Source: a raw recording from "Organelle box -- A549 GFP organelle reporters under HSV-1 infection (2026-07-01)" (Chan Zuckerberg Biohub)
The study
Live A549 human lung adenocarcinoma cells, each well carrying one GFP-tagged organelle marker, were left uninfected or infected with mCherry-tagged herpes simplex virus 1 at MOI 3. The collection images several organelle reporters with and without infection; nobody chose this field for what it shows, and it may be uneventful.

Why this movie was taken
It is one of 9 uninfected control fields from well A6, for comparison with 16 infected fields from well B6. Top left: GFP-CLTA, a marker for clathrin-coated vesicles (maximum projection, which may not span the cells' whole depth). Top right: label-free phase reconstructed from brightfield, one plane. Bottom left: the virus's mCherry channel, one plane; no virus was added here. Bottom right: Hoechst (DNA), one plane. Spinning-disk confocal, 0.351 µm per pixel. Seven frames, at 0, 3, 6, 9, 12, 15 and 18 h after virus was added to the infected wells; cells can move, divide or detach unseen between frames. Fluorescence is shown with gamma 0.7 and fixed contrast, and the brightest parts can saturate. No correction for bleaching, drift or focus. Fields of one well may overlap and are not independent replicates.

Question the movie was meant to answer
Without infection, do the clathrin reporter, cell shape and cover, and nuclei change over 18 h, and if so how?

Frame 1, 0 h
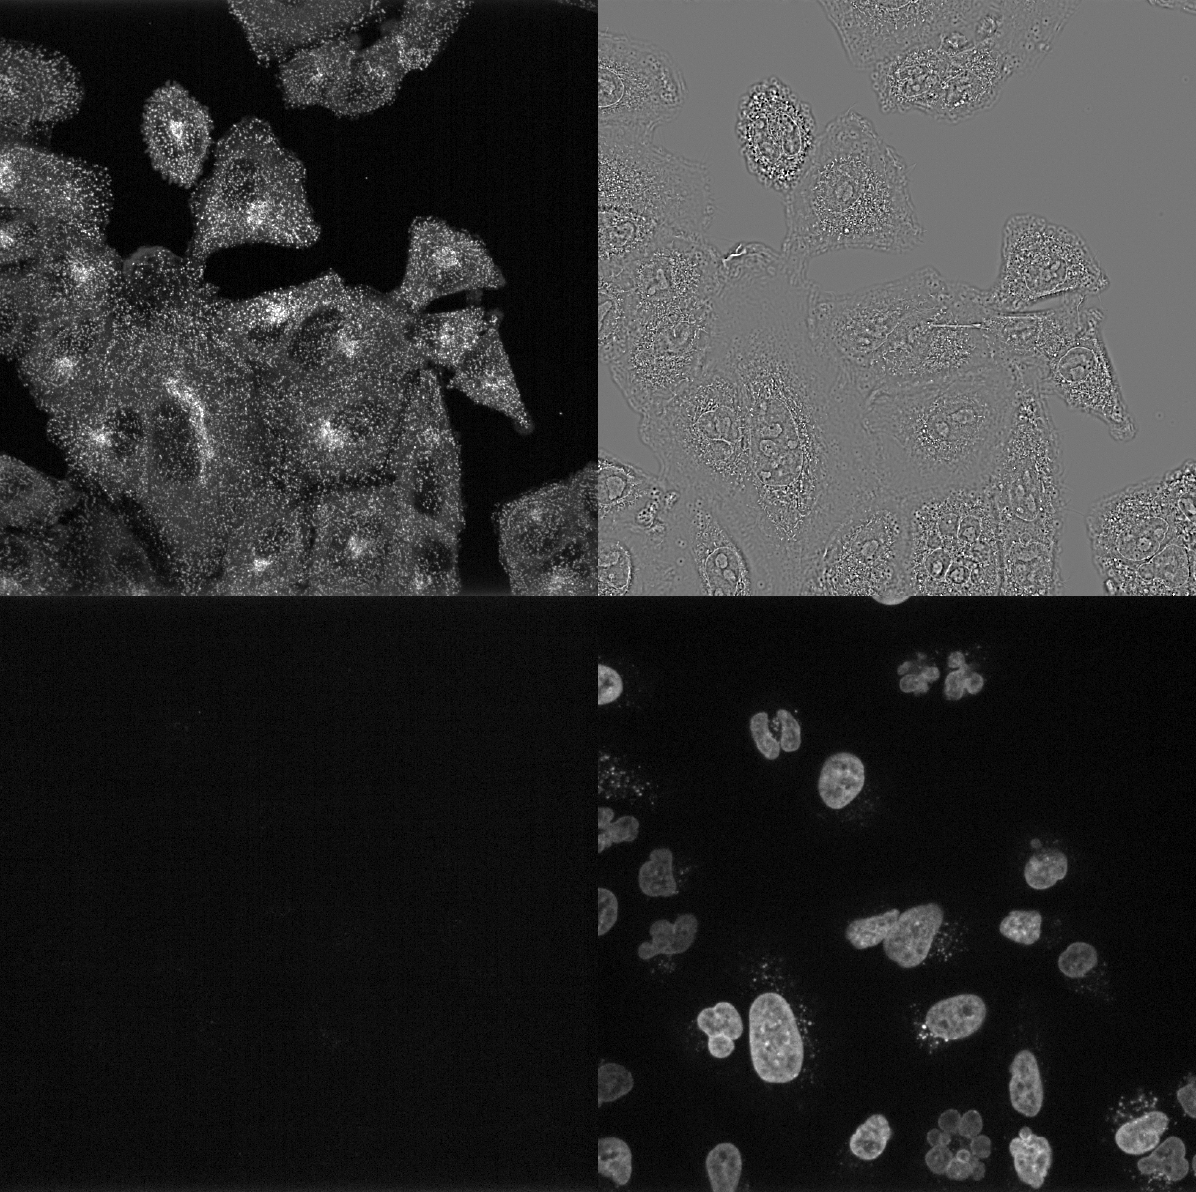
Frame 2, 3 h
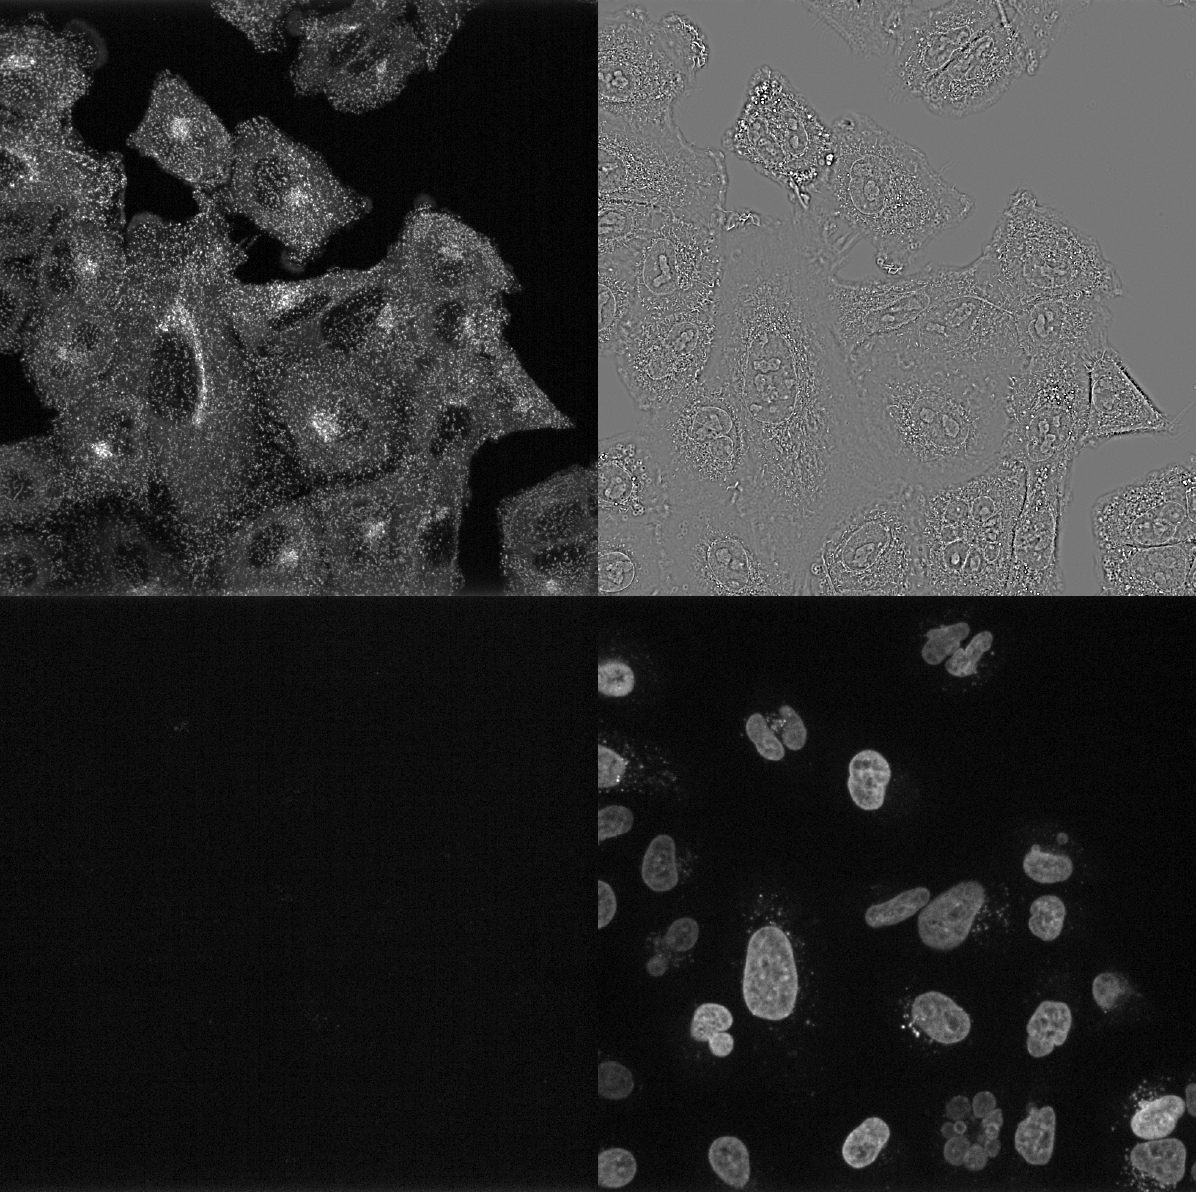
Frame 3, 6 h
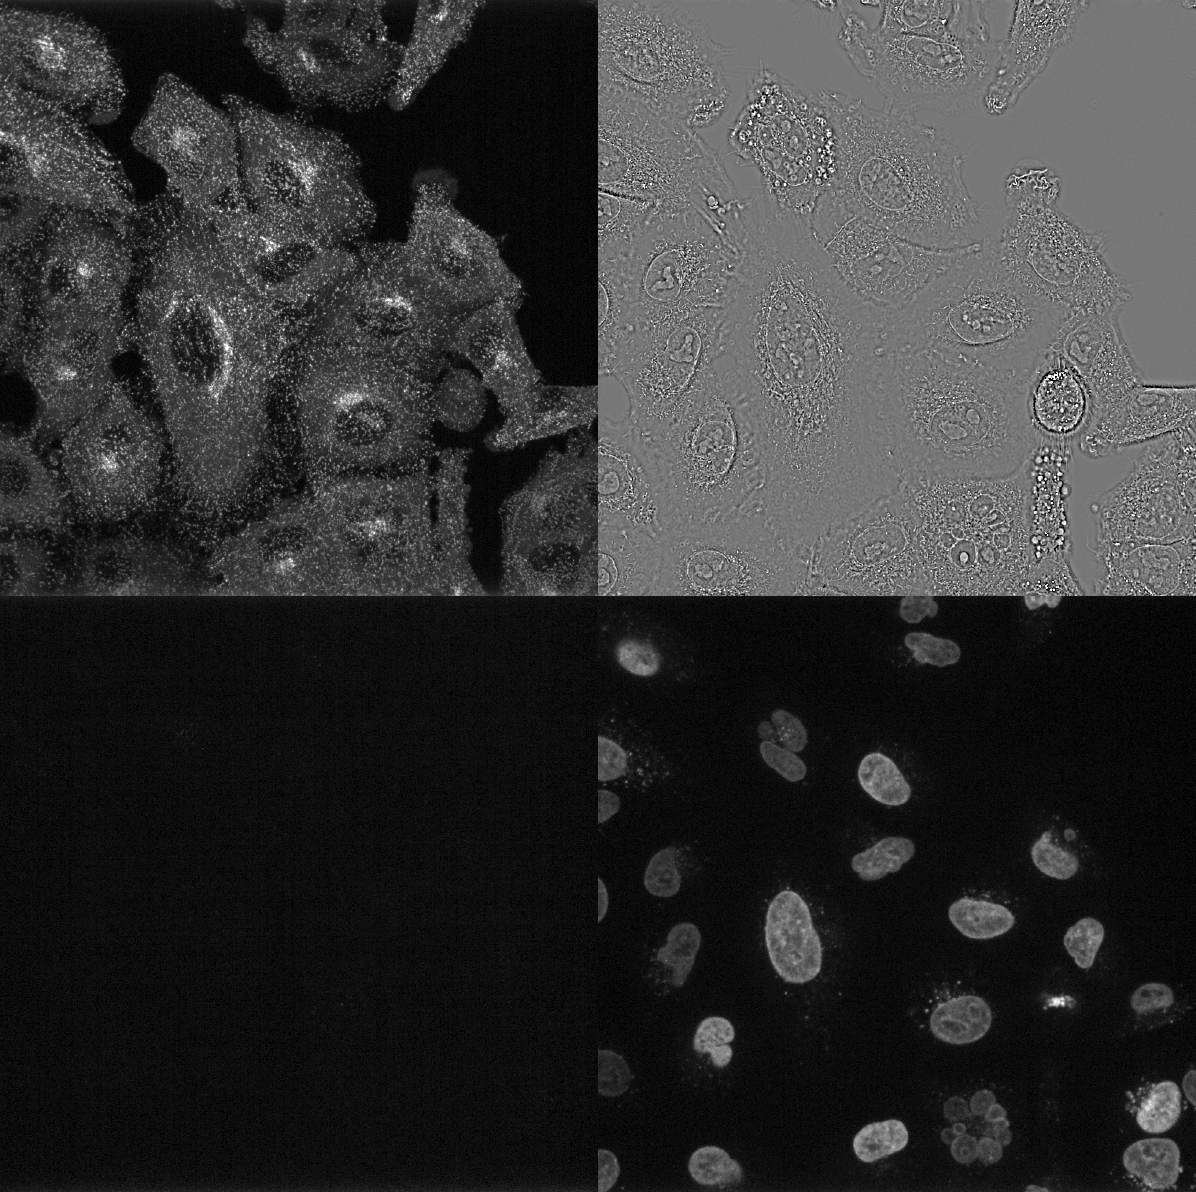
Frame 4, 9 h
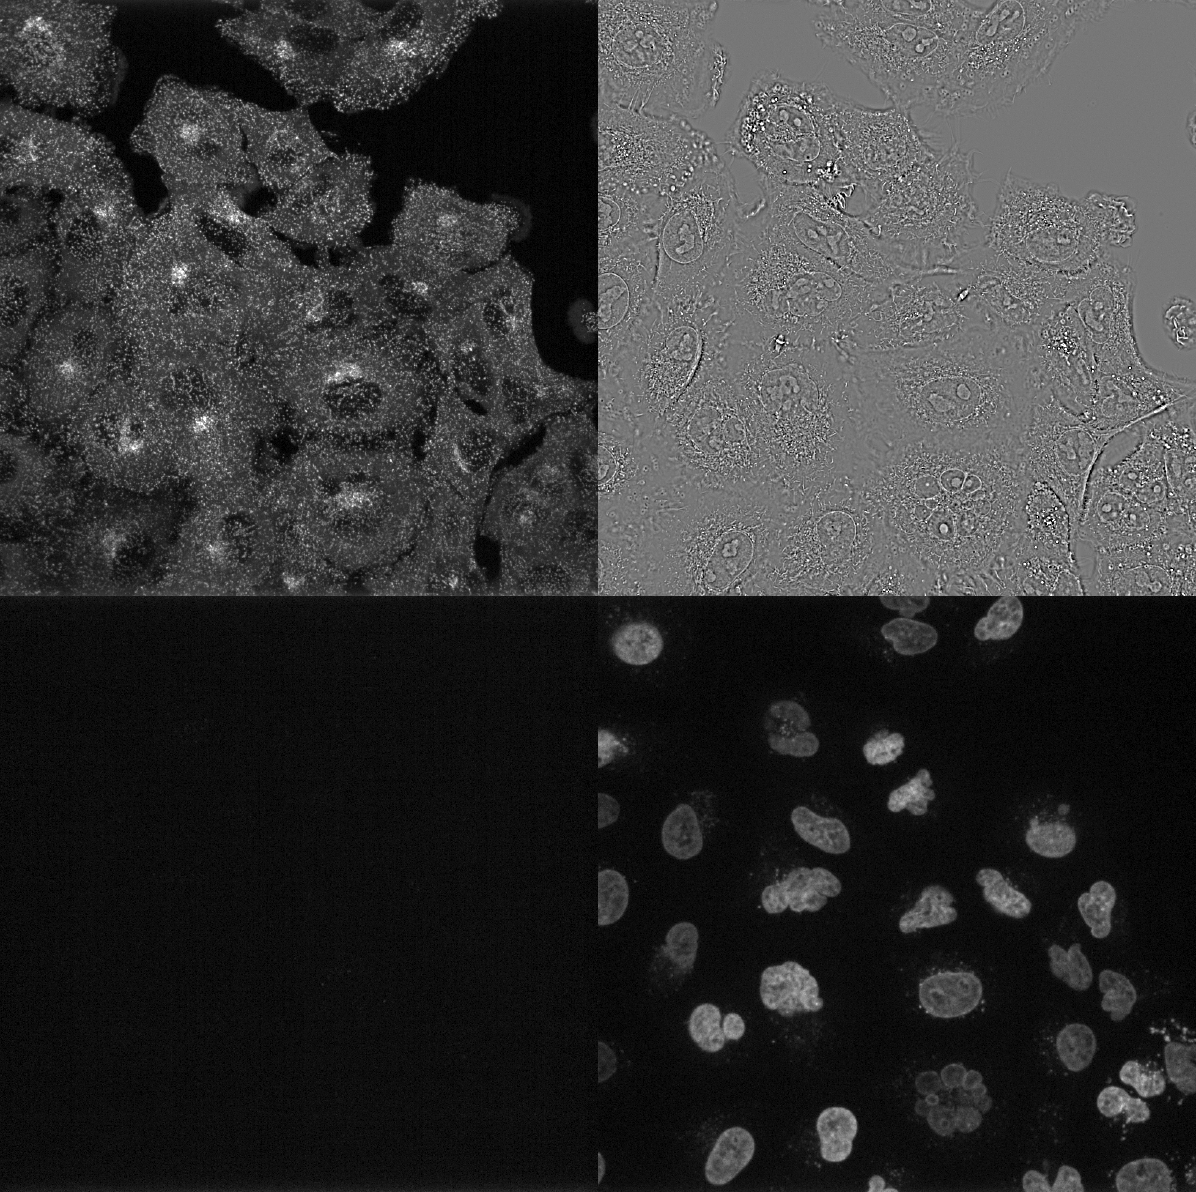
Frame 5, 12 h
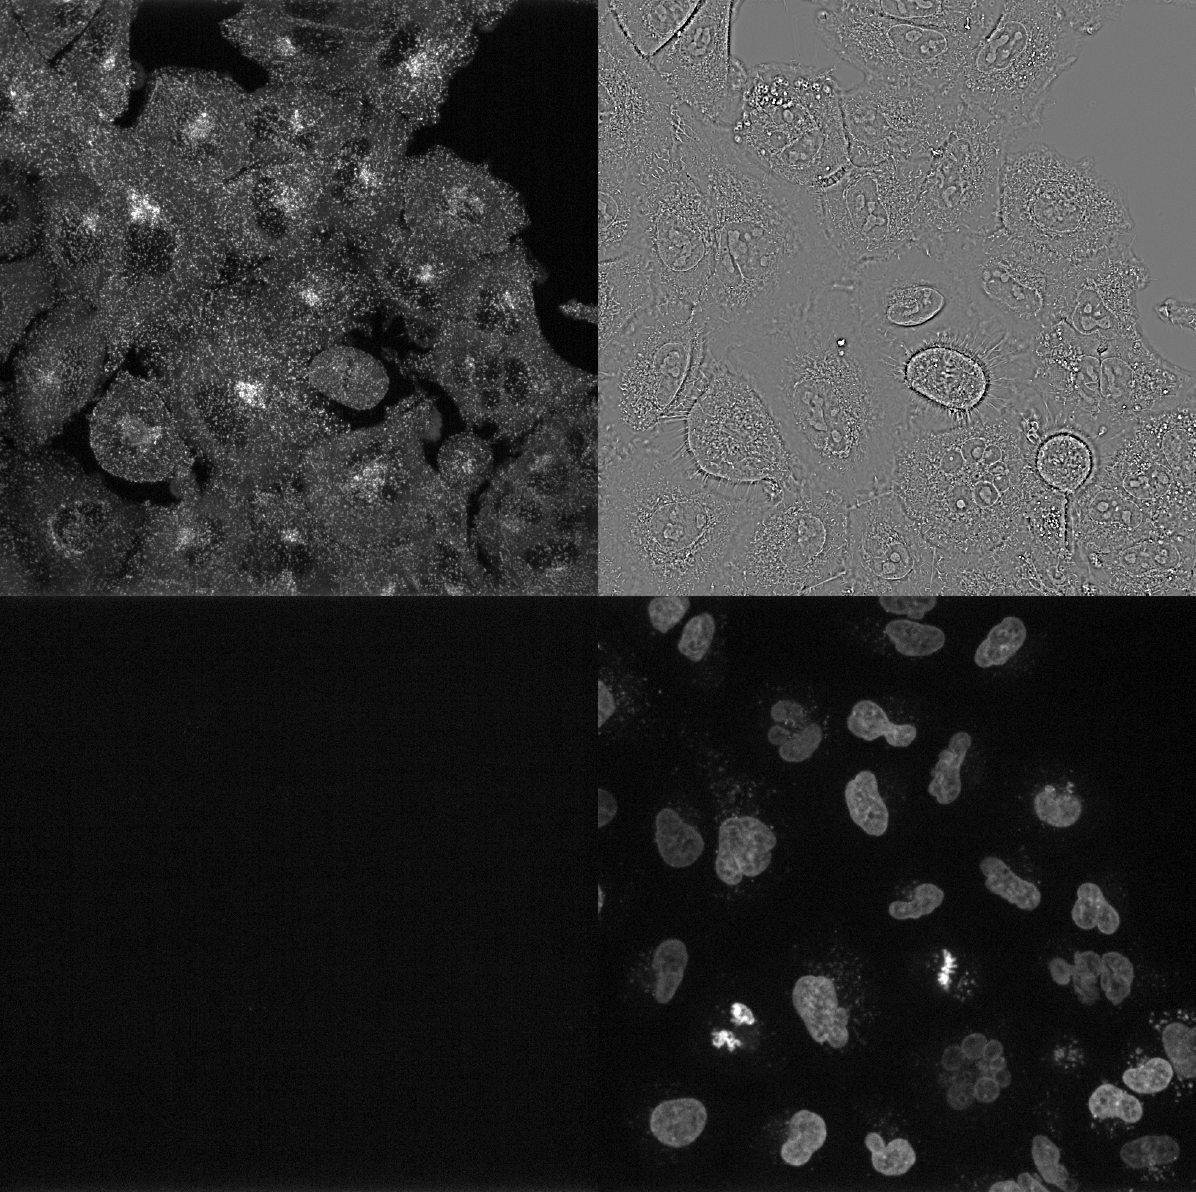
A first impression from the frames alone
A rosette of about ten nuclear bodies stays ringed around a single clathrin cluster for 18 h without dividing. Seen: the Hoechst rosette is present in all seven frames while neighbours divide around it. One juxtanuclear GFP-CLTA cluster lies near the middle of the ring at the start and the end, and peripheral puncta look ordinary. Established: mitotic slippage or failed cytokinesis can leave multiple micronuclei, and Golgi/recycling membranes usually gather at the centrosome. Inference: a single organising region may hold both the membranes and the ring of nuclear bodies, so severe nuclear fragmentation need not fragment the trafficking centre. Single-plane Hoechst cannot show whether the bodies are joined as one lobed or ring-shaped nucleus. A 12 h or shorter cycle is not expected, so 18 h without division does not prove arrest.

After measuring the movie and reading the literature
Broken-up nucleus rings one vesicle hub, unchanged 18 h
In one uninfected lung cancer cell, a nucleus divided into roughly eight to ten rounded bodies kept the same flower-like layout around a single patch of clathrin-rich membrane in all seven images over 18 hours, while the cell moved and neighbouring cells divided.

What cannot be tested comes first. Nothing here shows a centrosome, a Golgi marker or separate nuclear envelopes. Hoechst is one plane and GFP a maximum projection, so depth and cause stay open.

What is seen is one cell in an uninfected field whose nucleus looks like a flower: roughly eight to ten pale, round bodies around a small gap, in 7 of 7 frames. One dominant GFP-clathrin cluster lies within 1.5-3.5 um of its centre in all seven, more than the first reader claimed. The centre is about twice as bright as cytoplasm outside the ring. Projection could still place the cluster above or below the ring.

In other nuclei of four control fields the clathrin peak lies at a median 0.91-0.93 nuclear radii from the centre; in the rosette it is at 0.11-0.30. Only 10-11 of about 545 repeated measurements reach that range, whatever search margin is used. Of the ten displayed, nine are multi-part, lobed or cleft nuclei. So a central hub goes with a divided nuclear outline and is not special to this rosette.

The layout is kept. A rotation scan of the Hoechst pattern fits best within 12 degrees in 6 of 6 intervals, with poorer fits beyond 30 degrees, while the cell travels about 46 um. Neighbours show mitotic figures at 6 and 12 h. A full mitosis hidden in a 3 h gap is therefore unlikely, but 18 h does not show arrest.

Some results go against a simple 'unchanged' story. The cluster grew from 31 to 80 um2 by 12 h while the population median fell. It was most off-centre at 18 h. The bodies threshold as one component, so a single lobed or ring nucleus is quite possible. Automatic body counting failed.

The best explanation is ordinary in kind: a multi-micronucleated or multilobed cell, probably from an earlier faulty mitosis, arranged around the usual pericentrosomal membranes. That is inference. None of the five other movies, viewed in every frame, has another stable rosette, so the claim covers one cell.

The record has no paper. The nearest opened work describes 'bunch of grapes' nuclei after paclitaxel; donut nuclei, non-proliferating multinucleated cells and drug-induced polynucleated A549 cells cover other parts. Following a clathrin cluster inside a spontaneous rosette was not found in ten searches, a limited test. The archive's 3D GFP and phase stacks could test depth; lamin, pericentrin and Golgi stains would test the mechanism.

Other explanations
(1) One continuous ring-shaped or multilobed nucleus: about 40%, compatible with the best explanation. For: it thresholds as one component in 7/7 frames, and donut nuclei are known. Against: separate-looking outlines and nucleolus-like bodies in phase. Undecided. (2) Cell fusion or repeated failed cytokinesis: about 10%. For: many nuclear bodies. Against: bodies of very unequal size, some small bright rings. (3) Early apoptosis: under 3%. Pale uncondensed bodies, cell spread and moving for 18 h. (4) Projection effect: about 10% that the cluster lies above or below the ring rather than in it. The GFP maximum projection cannot give depth. A mere gap between bodies is disfavoured because the centre is about twice as bright as cytoplasm outside, although thicker cytoplasm at the centre could add to this. (5) Chance overlap: under 2%, given 7/7 central frames while the cell travels.

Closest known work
Nearest: PMC5717346 (opened), 'bunch of grapes' multi-micronucleated cells after a paclitaxel-disturbed mitosis. Same nuclear form; differs in being drug-caused, and the passages read do not follow a clathrin hub. PMC10822581 (opened): donut nuclei whose void holds cytosolic components, in 80% of cell lines screened (citing Almacellas 2021, not opened). Same central void; differs in being one torus. PMC8035210 (opened): tracked multinucleated cells stop proliferating, after CENP-E inhibition; consistent with no division here, but 18 h cannot test it. PMC6199859 (opened): staurosporine makes polynucleated, almost non-dividing A549 cells, reported in treated but not untreated cultures; this cell is untreated. PMC7290758 (opened): the Golgi is compact by the centrosome in G1 and spreads later. PMC8834581 (opened): the Golgi ribbon often lies next to centrosome and nucleus. PMC9968706 (opened): most micronuclei persist within a HeLa cell cycle. PMC11786023 and PMC8765745 (search openings only): microtubules may break malleable nuclei under taxanes. Left as new: following one clathrin cluster inside one spontaneous rosette for 18 h.

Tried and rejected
Watershed body counting failed as contrast dropped and bodies overlapped. Apparent whole-rosette spinning, suggested by the changing place of a small bright ring body, was rejected by marked bodies and the rotation scan; there are probably two such bodies at different depths. Hoechst total as a ploidy estimate was rejected: one plane, unequal staining, falling brightness. Search-margin dependence of the control was tested and made no difference. A dark-gap explanation was tested with the radial profile. Growth of the cluster to 12 h is reported but not interpreted: one cell, no focus correction. The first panel script failed on array shape. Not testable here: 3D position, separate envelopes, centrosome number, cluster identity, cell-cycle arrest.

